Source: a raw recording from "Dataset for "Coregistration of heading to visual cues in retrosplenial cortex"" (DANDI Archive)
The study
The authors image calcium activity in posterior dysgranular retrosplenial cortex of awake, head-fixed mice in a round, air-floated chamber with visual cues on its wall, and ask how this cortex relates the sense of heading to visual landmarks. Local excitatory neurons or incoming axons are imaged; heading changes by motor, by the mouse's paws, or by turning the mouse.

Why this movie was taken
It is one of many recordings. Here a motor turns wall and floor around female mouse SKKS089 (Slc17a7-Cre, GCaMP6s in excitatory neurons; brighter when calcium rises with firing). The wall has one black cue on a noise pattern; cue position was not recorded. This is from the first rotation block, lit according to the protocol. Single two-photon fluorescence panel, 1.36 µm per pixel (about 650 µm across), 59.6 s, one frame per 0.4 s (four raw frames averaged; timing assumes 10 frames/s, although the file states about 20). Heading starts at 230 degrees; full turns back to it end at 16.9, 30.8, 44.6 and 58.6 s. Sideways motion is corrected but focus shifts remain; contrast is fixed; orientation may be rotated or mirrored.

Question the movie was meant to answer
Does the activity of individual neurons vary with heading as the chamber turns, and is any such pattern repeated across turns?

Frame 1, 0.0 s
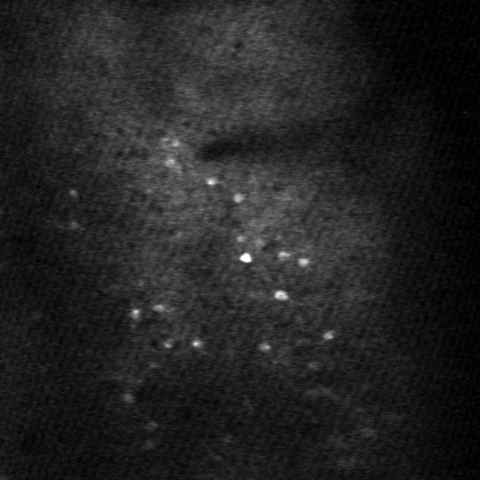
This is a population of excitatory neurons in posterior dysgranular retrosplenial cortex, a region that in other work combines visual input with head-direction signals carried from the anterior thalamus. When a neuron fires, calcium enters through voltage-gated channels and binds GCaMP6s, which brightens within a few hundred milliseconds and fades over a second or more, so each soma reports a smeared, delayed version of its spiking. Here the head stays fixed while the motor turns wall and floor, so changing heading probably reaches the cortex through moving visual cues and the floor shifting under the paws, without the vestibular input that in other work dominates retrosplenial coding of turning speed (PMC8823706). A heading-tuned cell should brighten over the same range of headings on every turn; a cell driven by arousal or movement need not.

At the 230-degree start, about twenty somata, each some 10–15 µm wide, stand out from dim neuropil, the mesh of dendrites and axons whose pooled calcium makes the diffuse haze. One central neuron is far brighter than its neighbours, and another nearby is moderately bright. These may be firing now, but one frame cannot separate activity from strong GCaMP expression or high resting calcium. Many other neurons are probably present but quiet and too dim to see. The dark band is probably the shadow of a surface blood vessel.

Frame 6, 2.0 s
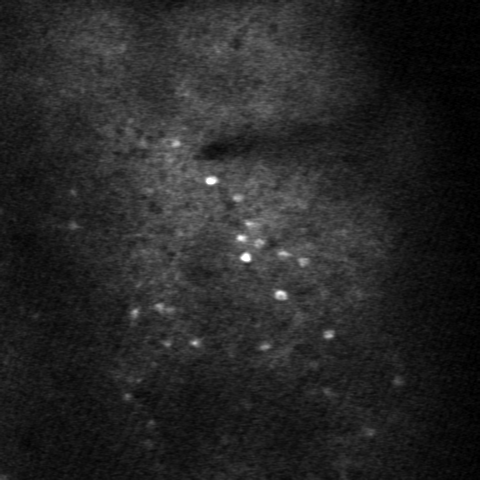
Individual neurons are changing their firing independently rather than the whole population rising together. The neuron beside the end of the vessel shadow brightens by 0.4 s and stays bright, a step that probably reflects a burst of spikes followed by continued firing or slow GCaMP6s decay. The moderately bright neuron noted earlier rises over the same first second, then fades by 2.0 s, so its starting brightness was not just fixed expression. A small soma next to the brightest cell climbs more gradually, and another just beyond it emerges from the neuropil at about 1.2 s. The brightest cell stays bright throughout, which still leaves its firing unresolved.

Staggered timing like this would fit cells tuned to different headings, but this is only a small part of the first turn, and arousal at the start of rotation could also recruit them. Several faint somata toward the edges appear or fade, partly perhaps because focus shifts, so I give those little weight.

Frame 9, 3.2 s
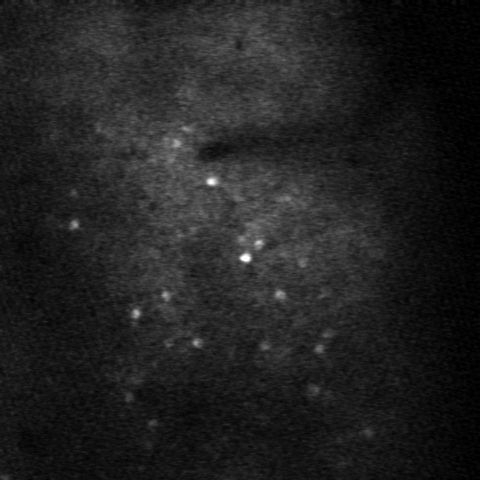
Part of this change probably comes from the imaging plane shifting in depth, so not every fade is a neuron falling silent. By 3.2 s most central somata and the neuropil are dimmer together. Several cells have dropped out beside others that appear, and one neuron has lost the dark centre where cytosolic GCaMP6s is excluded from its nucleus. The small soma next to the brightest cell loses much of its light within 0.4 s, which is fast for GCaMP6s decay. The earlier note may therefore have leaned too heavily on staggered timing in the small central cells.

Real activity is the better reading where a cell goes against the general dimming. A neuron out to the side of the main group brightens steadily and is clearest at 3.2 s. The other small neighbour of the brightest cell rises by 2.4 s, holds at 2.8 s, then dims, like a brief burst, though refocusing could also do this. The brightest cell and the one near the vessel shadow stay bright, the latter weakening. Only recurrence at the same headings on later turns could link these cells to heading.

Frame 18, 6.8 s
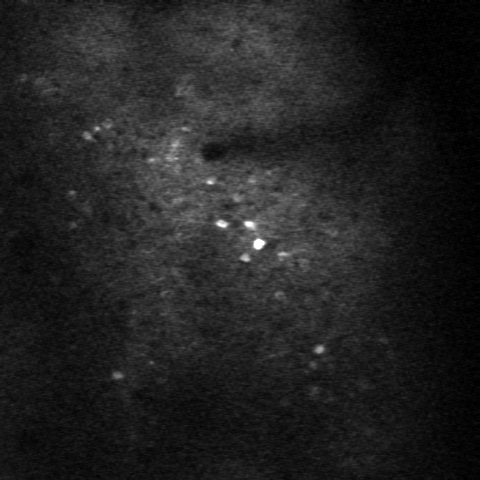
Activity now passes from one central neuron to the next, the clearest candidate so far for heading-related firing. The long-bright cell flares again by 5.6 s, then fades over about a second, a plausible GCaMP6s decay. The adjacent neuron, only faint at 4.4 s, is brighter than it by 5.6 s and stays so, which suggests strong or continued firing. A third neuron brightens by 6.4 s and a fourth by 6.8 s. Opposite changes in cells this close are hard to explain by arousal alone, and the long-bright cell's signal is clearly not just fixed expression.

Focus still complicates this. Somata blur and dim together from about 4.0 to 4.8 s, then sharpen, so the 5.6 s flare is partly refocusing. Several lower somata do not recover, and a small cluster emerges toward one side, perhaps because a different depth is now imaged. Turning is not steady: the recorded heading creeps from about 270 to 290 degrees until 4.5 s, then sweeps to 348 by 6.8 s, a third of the first turn. The handover therefore comes as the chamber speeds up, so a response to motion onset is an alternative to tuning, and the sequence must recur at matching headings to count.

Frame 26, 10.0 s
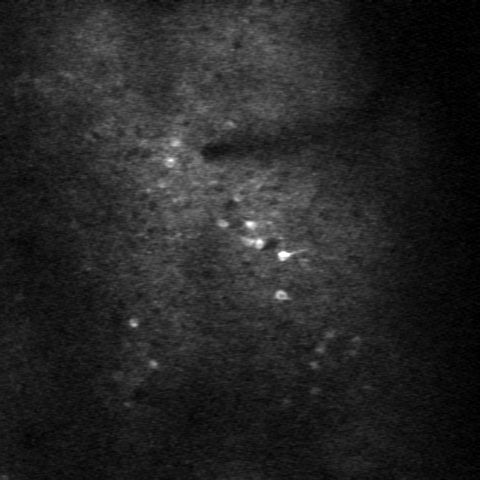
Activity moves on to other neurons nearby, extending the candidate sequence. The neuron brightest at 6.8 s stays strong until about 8.8 s, then dims, while its partner on the far side of the central group fades gradually, as expected if firing drops and GCaMP6s unbinds calcium. A neighbour, faint until 7.2 s, brightens sharply by 8.0 s along with a thin process, probably a proximal dendrite sharing its calcium rise. It dims, then flares again at 10.0 s, which suggests two bursts. Just beyond it, a neuron already visible as a faint ring brightens at 10.0 s while keeping its dark nucleus, so new firing is likelier than refocusing.

The recorded heading nearly stops at 0 degrees from about 7.6 to 8.8 s, so the fading then happened with the chamber almost still, whereas the 10.0 s flares arrive as turning resumes and could follow motion onset rather than heading. Heading is now 26 degrees, a little over two-fifths of the turn. Cells near the vessel shadow and farther out also appear by 10.0 s, but the shadow changes shape and others vanish, so depth probably contributes. Nothing has yet repeated.

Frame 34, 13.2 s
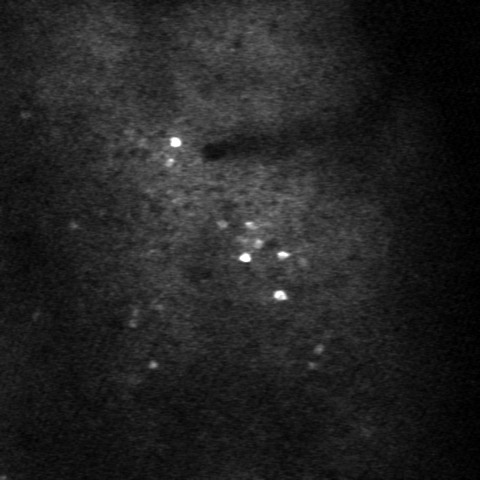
Three neurons now rise one after another, but one of them is an old acquaintance. A soma just off the vessel shadow's tip jumps within 0.4 s, peaks around 11.2–12.0 s with a thin process briefly visible, and is still bright at 13.2 s; that outlasts a single burst and suggests sustained firing. It is a different cell, about 70 µm from the neuron that lit at 0.4 s. The ring-shaped cell beyond the central group also brightens by 10.4 s and stays bright, its dark nucleus partly filled in, probably by out-of-focus cytosolic light. The central neuron that dominated the start, nearly dark at 10.0 s, reappears by 11.2 s and climbs to its brightest at 12.8–13.2 s, as GCaMP6s would during continued spiking. It has now been active near 230–285, 310–340 and 64–136 degrees, so a single narrow preferred heading is unlikely.

Meanwhile the neuron with the visible dendrite dims slightly as its process fades, and two central somata decline over seconds. The vessel shadow barely changes, so large focus shifts are unlikely to explain these opposite trends, though smaller ones may dim peripheral somata.

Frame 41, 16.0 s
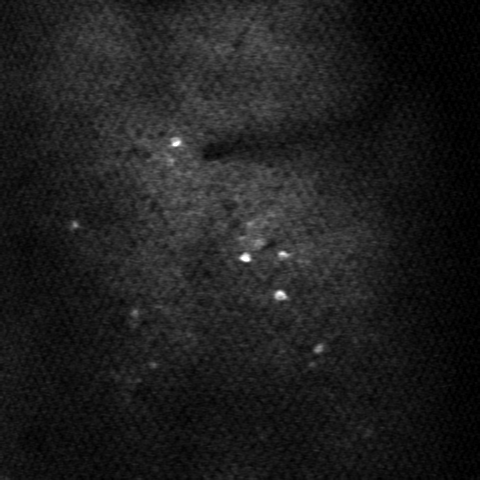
The neurons recruited around 10-13 s mostly keep firing, so the candidate sequence slows instead of passing to a new central group. The soma off the vessel shadow's tip, the ring-shaped cell and two central neurons are still bright at 15.2 s. Without new spikes, GCaMP6s would probably have faded noticeably, although clipping at the brightest levels could hide some decline. Two somata outside this group, one far to the side and one below the ring cell, become clearer by 15.2 s and stay so as others weaken, which suggests new firing.

At 14.4 s the central somata blur and dim while a lower pair brightens, and both reverse by 15.2 s; that is probably a brief depth shift. The overall dimming by 16.0 s may also be partly optical.

Heading is now 207 degrees, nearing its start value. The neuron below the shadow that lit at 0.4 s stays dark, while the tip soma, only faint at the start, is strongly active. Neither therefore supports a simple return of the starting pattern so far.

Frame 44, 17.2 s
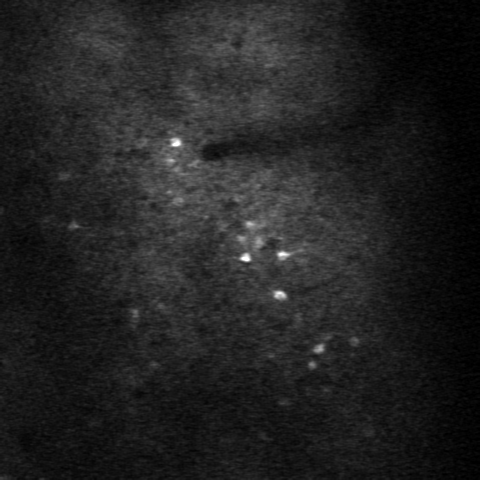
The same few neurons stay active as the first turn ends, at 16.9 s, so this gives the first rough comparison at matched heading. The starting pattern returns only in part. The two strongest starting cells, the dominant central neuron and the ring-shaped cell, are again bright at 230 degrees, but both have been active for over four seconds, so lingering or sustained firing explains this as well as tuning. The neuron below the shadow that lit at 0.4 s is dark, whereas the soma off the shadow's tip, faint at the start, is now strong. Those two argue against a repeat.

Another central neuron is dimmer at 16.4–16.8 s, then brightens by 17.2 s as a thin process, probably a dendrite, lights up beside it, which would fit a new burst. It is the dendrite-bearing cell of the first turn, so this burst falls well away from its earlier ones near 0 and 26 degrees. Several faint somata sharpen in the same frame and the ring cell changes shape, so a depth shift may contribute. The lower soma of the pair beyond the ring cell brightens more gradually from 16.0 s, making new firing more plausible there.

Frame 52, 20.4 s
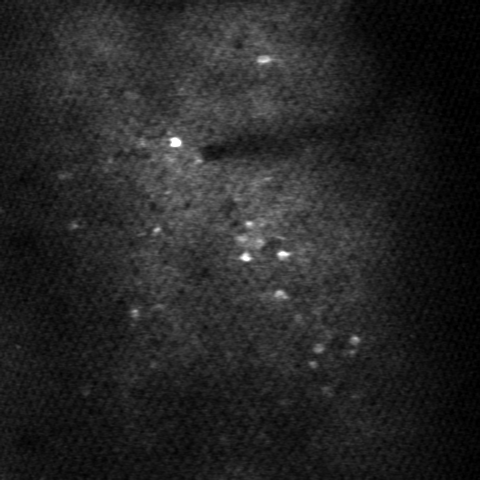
Activity early in the second turn mixes persistent firing with new recruitment, and it does not simply replay the first turn. The soma off the vessel shadow's tip brightens by 18.4 s and stays near or at the display limit through 20.4 s. Renewed firing is likelier than lingering calcium. Its signal has now lasted about ten seconds and nearly 285 degrees of turning, which argues against narrow heading tuning, though arousal could also sustain it.

The central neuron left of the one with the thin process dims from 17.6 to 19.6 s, then jumps at 20.4 s. This is the dominant starting cell, and its jump at 320 degrees falls close to its 5.2 s flare at 311, a first hint of recurrence. The flare then was partly refocusing, and both follow the chamber speeding up after a slow stretch near 280 degrees, so a motion-linked response is possible. The ring-shaped cell fades slowly after 18.8 s. A neuron beyond the vessel shadow emerges faintly at 18.8 s and is clear by 20.0–20.4 s, so it is probably newly firing.

Two small somata off to the side sharpen at 20.0 s as the shadow's tip changes, so refocusing may contribute; the honeycomb texture then is interference, not tissue.

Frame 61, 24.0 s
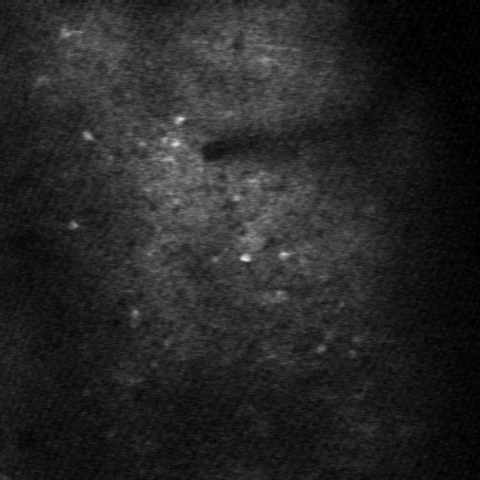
Activity keeps alternating between central neurons, and the long-active tip cell finally declines. The left central neuron peaks at 20.8–21.6 s while its neighbour with the thin process dims; that neighbour then flares, process included, at 22.4 s. It is the dendrite-bearing cell of the first turn, and both this flare and the one at 7.6–8.0 s come at about 0 degrees, so the headings match. That is a hint of recurrence, weakened by its other bursts, including one near 17 s, and because turning nearly pauses at 0 degrees on both turns.

The soma off the shadow's tip dims from 22.8 s, partly rebounds, then dims again. Its signal ran from 36 degrees on the first turn almost to 6 on this one, most of a full circle, so any tuning is very broad; renewed brightening near 36 degrees, just before 25 s, would support it. The neuron beyond the shadow fades over seconds, as expected if firing stops.

Blur at 22.8 s and several somata and fine processes appearing together at 24.0 s suggest depth shifts, so these newcomers and the final dimming are not clear firing changes.

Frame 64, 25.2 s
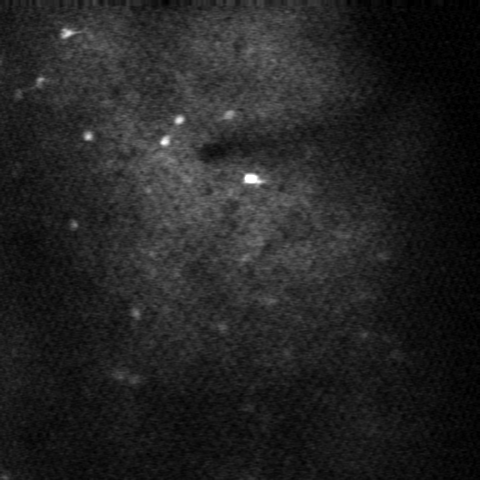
The imaging plane probably moves to a different depth here, replacing much of the visible set of neurons. Between 24.4 and 25.2 s the soma off the shadow's tip, the ring cell, the dendrite-bearing neuron and other central somata all fade toward the background, too fast and too much together for GCaMP6s decay, while other somata grow clear around and beyond the shadow. The fine tissue texture changes with them and has not returned by 25.2 s, so cells that vanish now cannot be called silent.

The tip cell's expected brightening near 36 degrees does not appear, but with the plane moving this is not a fair test. The neuron that becomes very bright is another one, below the shadow and about 110 µm from the tip cell. It is clear at 24.4 s, very bright at 24.8 s and at the display limit with a short process, probably a proximal dendrite, by 25.2 s. At 24.8 s some of the earlier somata are still visible, so new calcium entry may contribute as well as refocusing. It was only faint at matching headings in the first turn, so nothing here shows a repeated response.

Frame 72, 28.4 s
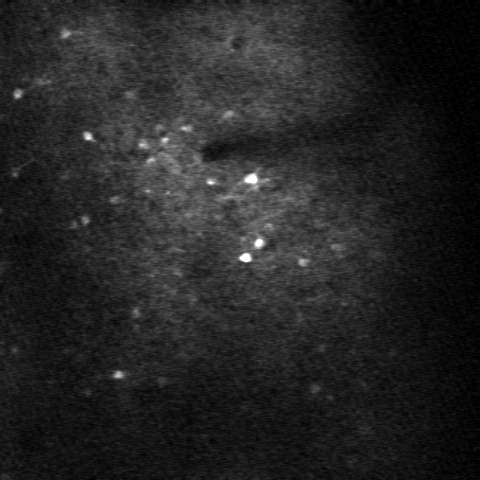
Neurons visible in the new plane fire at staggered times, though refocusing still shapes the early part. The neuron below the vessel shadow stays at or near the display limit through 28.4 s, which probably reflects continued firing. At these headings in the first turn it was dark, and the soma off the shadow's tip that was active then is not visible now, so the response does not repeat, at least across the two depths.

Below it, one soma climbs from faint at 25.6 s to very bright by 26.8 s, near 104 degrees, and holds there. It is the dominant starting neuron, which rose between 64 and 121 degrees on the first turn, a rough match; but tissue texture sharpens over the same second, so part of the climb is probably refocusing. Its close neighbour stays dim until 28.0 s, then jumps by 28.4 s while the first holds steady, which suggests separate spiking. The small neuron just below the shadow's tip, the one that lit at 0.4 s, reappears by 26.8 s and persists.

An upper soma near the tip fades over about two seconds, consistent with falling calcium. Other cells swap in and fine processes sharpen by 28.4 s, so not every change can be read as firing.

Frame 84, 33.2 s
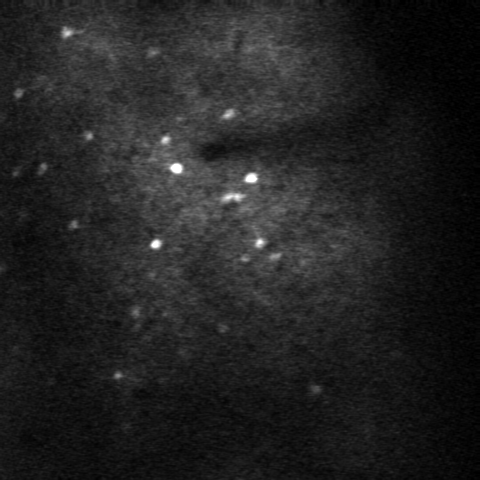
The upper neuron below the vessel shadow keeps firing across the end of the second turn at 30.8 s, but this is not a repeat. It has stayed near the display limit since about 25 s, whereas it was dark when the first turn ended; depth could explain the difference, and slow arousal could sustain the signal.

Around it, activity passes between neurons. A soma left of the lower pair is faint at 30.0 s but very bright by 30.8 s. A second soma off the shadow's tip, about 35 µm from the one active in the first turn, jumps between 31.2 and 31.6 s; both stay bright, suggesting continued spiking. An elongated signal below the upper neuron, possibly two somata, brightens more gradually. In the lower pair, the lower cell fades from about 31 s while its neighbour holds until 32.8 s, as expected if they stop firing separately. The lower cell is the dominant starting neuron, and it also faded over similar headings, about 260–300 degrees, on the previous pass, a modest recurrence.

Fine processes and the shadow's edge soften at 33.2 s, so the latest dimming is probably partly optical.

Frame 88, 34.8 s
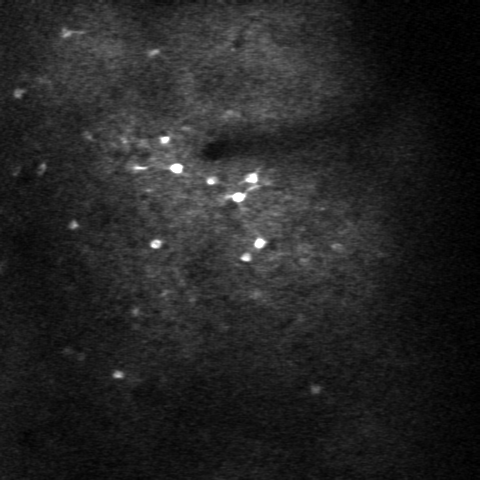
The lower neuron under the vessel shadow is now probably firing strongly. At 33.6 s its elongated signal resolves into a small soma, and by 34.8 s the soma reaches the display limit with a dendrite-like process lit beside it. My earlier "possibly two somata" now fits one soma with processes better. The upper cell of the lower pair also brightens steadily, as expected while calcium accumulates during repeated spikes.

Two other somata appear abruptly at 34.0 s: the small neuron just below the shadow's tip and the lower cell of the pair. Fine processes sharpen then and one cell later regains its dark nucleus, so a depth shift probably helps reveal them. Still, the lower cell has now jumped near 310–320 degrees on three successive passes, at 5.2, 20.4 and 34.0 s, the best recurrence candidate so far. Refocusing at two of those times, and the chamber speeding up just before each, leave it uncertain. The soma beyond the shadow fades over about a second, through firing or focus.

The upper neuron under the shadow remains bright but weakens slightly at 34.8 s. It was dark at these headings on the previous two passes, so its present activity is not a repeated heading response.

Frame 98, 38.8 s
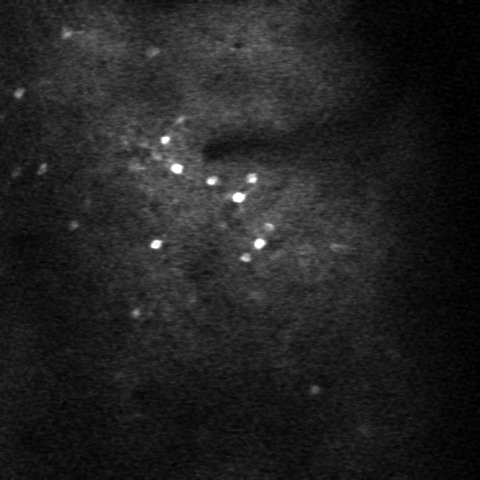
The neurons below the vessel shadow mostly keep firing as heading passes 0 degrees. The adjacent pair stays bright through 38.0 s, though clipping could hide partial dips. On the previous pass near 11–20 degrees the upper cell was only beginning to rise, whereas now it is already strong and then weakens, which leaves sustained firing or arousal more plausible than repeatable tuning. By 38.8 s the upper cell is dimmer while the lower stays near the display limit. The dendrite-bearing cell that flared near 0 degrees on the first two turns is not seen, but it has been missing since the depth shift near 25 s, so this does not test it.

The soma left of the lower pair dims over about two seconds, then recovers sharply by 38.0 s as turning resumes, probably through new spikes. Its two rises, near 210–220 and 2–11 degrees, lie about 150 degrees apart, arguing against one narrow preferred heading. The lower cell of the lower pair brightens by 35.6–36.0 s and fades by 38.8 s, so these neighbours do not follow one shared signal.

Dendrite-like processes vanish together by 38.8 s as the shadow's tip changes, so a depth shift probably contributes to that final dimming.

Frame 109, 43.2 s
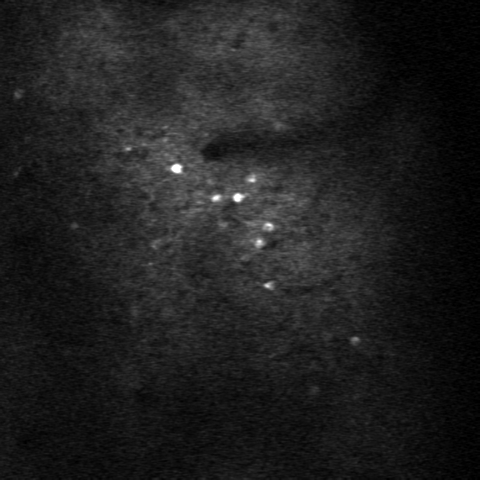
Firing shifts from one set of neurons to another. The soma left of the lower pair fades over about four seconds, its dark nucleus visible through the early decline, so falling calcium is likelier than focus loss alone. Two upper central cells and both cells of the lower pair also fade at different rates. Meanwhile a soma just above the pair brightens between 39.6 and 40.8 s and stays fairly bright, and two small somata, one beside the lower cell under the shadow and one beneath the pair, emerge around 41 s and climb through about 43 s, as expected with repeated spikes.

The matching headings on the last turn saw the lower cell of the pair rise, near 90–104 degrees; it is now fading over that range, so that possible recurrence fails. The soma above the pair is a different neuron, which showed only faint bumps near 78 degrees in the first turn and 150–175 in the second, so its strong rise is at most a weak repeat. Of the two neurons under the shadow, the upper rebounds only until about 41.6 s, unlike its sustained response at these headings last turn; the lower stays bright.

Outlying somata dim together by 43.2 s, so a slight depth drift probably contributes.

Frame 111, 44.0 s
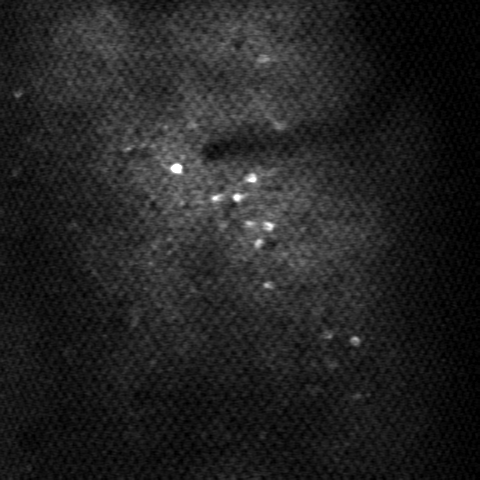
Near the end of the third turn, the upper of the two neurons under the vessel shadow probably fires again. It dims at 43.2–43.6 s, then brightens sharply by 44.0 s while the neuron below it weakens slightly, so a shared arousal signal or uniform refocusing does not explain this well. It is bright again near 230 degrees, as at the end of the second turn, but it was dark at the end of the first, and now rises less than a second before the turn ends instead of about 6 s, so at most part of the response repeats.

A soma left of the ring-shaped upper cell of the lower cluster emerges at 43.6 s and is clearer by 44.0 s. It is not the soma that rose left of the lower pair near 30 s, which lies about 130 µm away, so this is not a recurrence; it was last active in the first turn and early in the second.

Outlying somata and a process beyond the shadow, seen before the depth shift near 25 s, reappear together at 44.0 s, so the plane is probably changing again. The second soma off the shadow's tip stays at the display limit, hiding any modulation.

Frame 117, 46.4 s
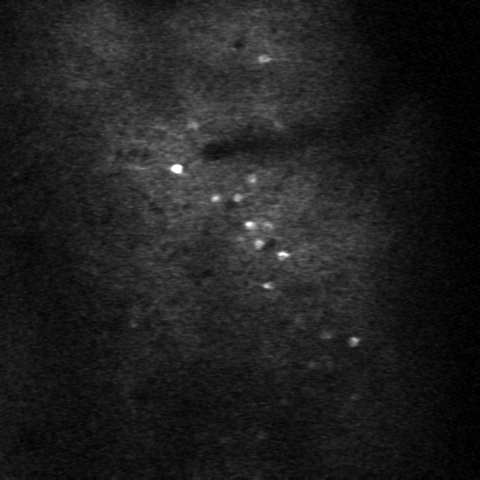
As the fourth turn starts (after 44.6 s), the plane returns toward its earlier depth and firing passes between close neighbours. A soma below the lower cluster, faint at 44.4 s, is very bright by 45.6 s, when a thin process lights beside it, so a spike burst probably raised calcium in soma and dendrite. Its place and process identify it as the dendrite-bearing neuron, unseen since the depth shift near 25 s; several others lost then also return and the tissue texture changes, so refocusing must account for part of its appearance. It was also active near 250–280 degrees on the first and second turns, a loose match for a cell active at many headings.

The soma left of the ring-shaped cell climbs from 44.4 s and stays bright while the ring cell fades over about 1.5 s, its dark nucleus still visible, which favours separate calcium changes there. That left soma has no counterpart at these headings last turn, when its depth was probably not imaged.

Both cells under the shadow fade from about 44.8 s. The upper one stayed bright through these headings on the previous turn, so its response does not repeat.

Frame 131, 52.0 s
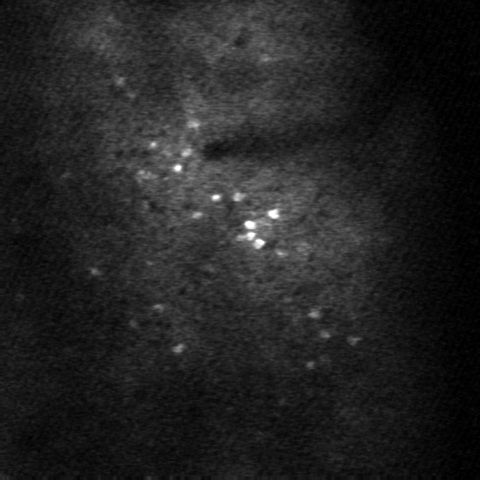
Firing strengthens in a few central neurons while another stops, but the last part of the change is mixed with refocusing. The soma beyond the left soma of the cluster, a faint patch at 50.0 s, brightens by 51.2 s and is very bright by 52.0 s, as calcium would during repeated spikes. The lower cell of the cluster, the dendrite-bearing neuron, dims by 47.2 s, rebounds with its process at 48.8–49.2 s, then fades over about two seconds, like a second burst ending. This burst comes near 330–340 degrees and is fading at 0, where the cell flared on the first two turns, so that recurrence is not confirmed.

The left soma stays bright throughout, now over seven seconds and about 150 degrees of turning, so any tuning is broad. In the first turn it was bright from roughly 330 to 100 degrees, which overlaps only the end of its present response.

By 52.0 s outlying somata sharpen together and processes beside the shadow's tip disappear, so refocusing probably reveals many of them. It may also explain the tip cell's shrinking signal and add to the central brightening.

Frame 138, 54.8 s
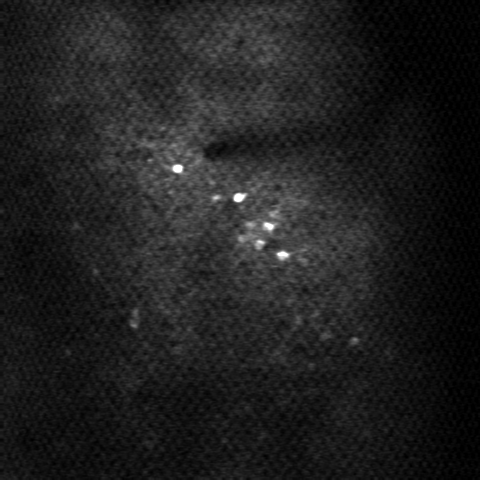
Neighbouring neurons in the central group again change in opposite directions, so this is not one shared arousal signal. Below the vessel shadow, a moderately bright soma brightens from 52.0 s, reaches the display limit by about 53 s and lights a curved process, probably a dendrite filled by repeated spikes, while the cell beside it fades over about two seconds. A central soma emerges around 52.4–52.8 s and stays bright as two others dim, and the dendrite-bearing cell, lowest of the group, rises from 52.4 s.

The cell with the curved process is the lower neuron under the shadow, which began its previous response near 270 degrees; now it rises near 20, so its onset does not repeat. The lowest cell also jumped near 16–26 degrees in the first turn, and the central soma rose near 70–100 degrees in the third, where it now peaks, so both are recurrence candidates over two turns. All three rises follow the chamber's near-stop at 0 degrees, so motion onset could be the trigger.

The cell off the shadow's tip dips at 52.8 s, then recovers, but outlying somata vanish as fine processes come and go, so a depth shift probably contributes.

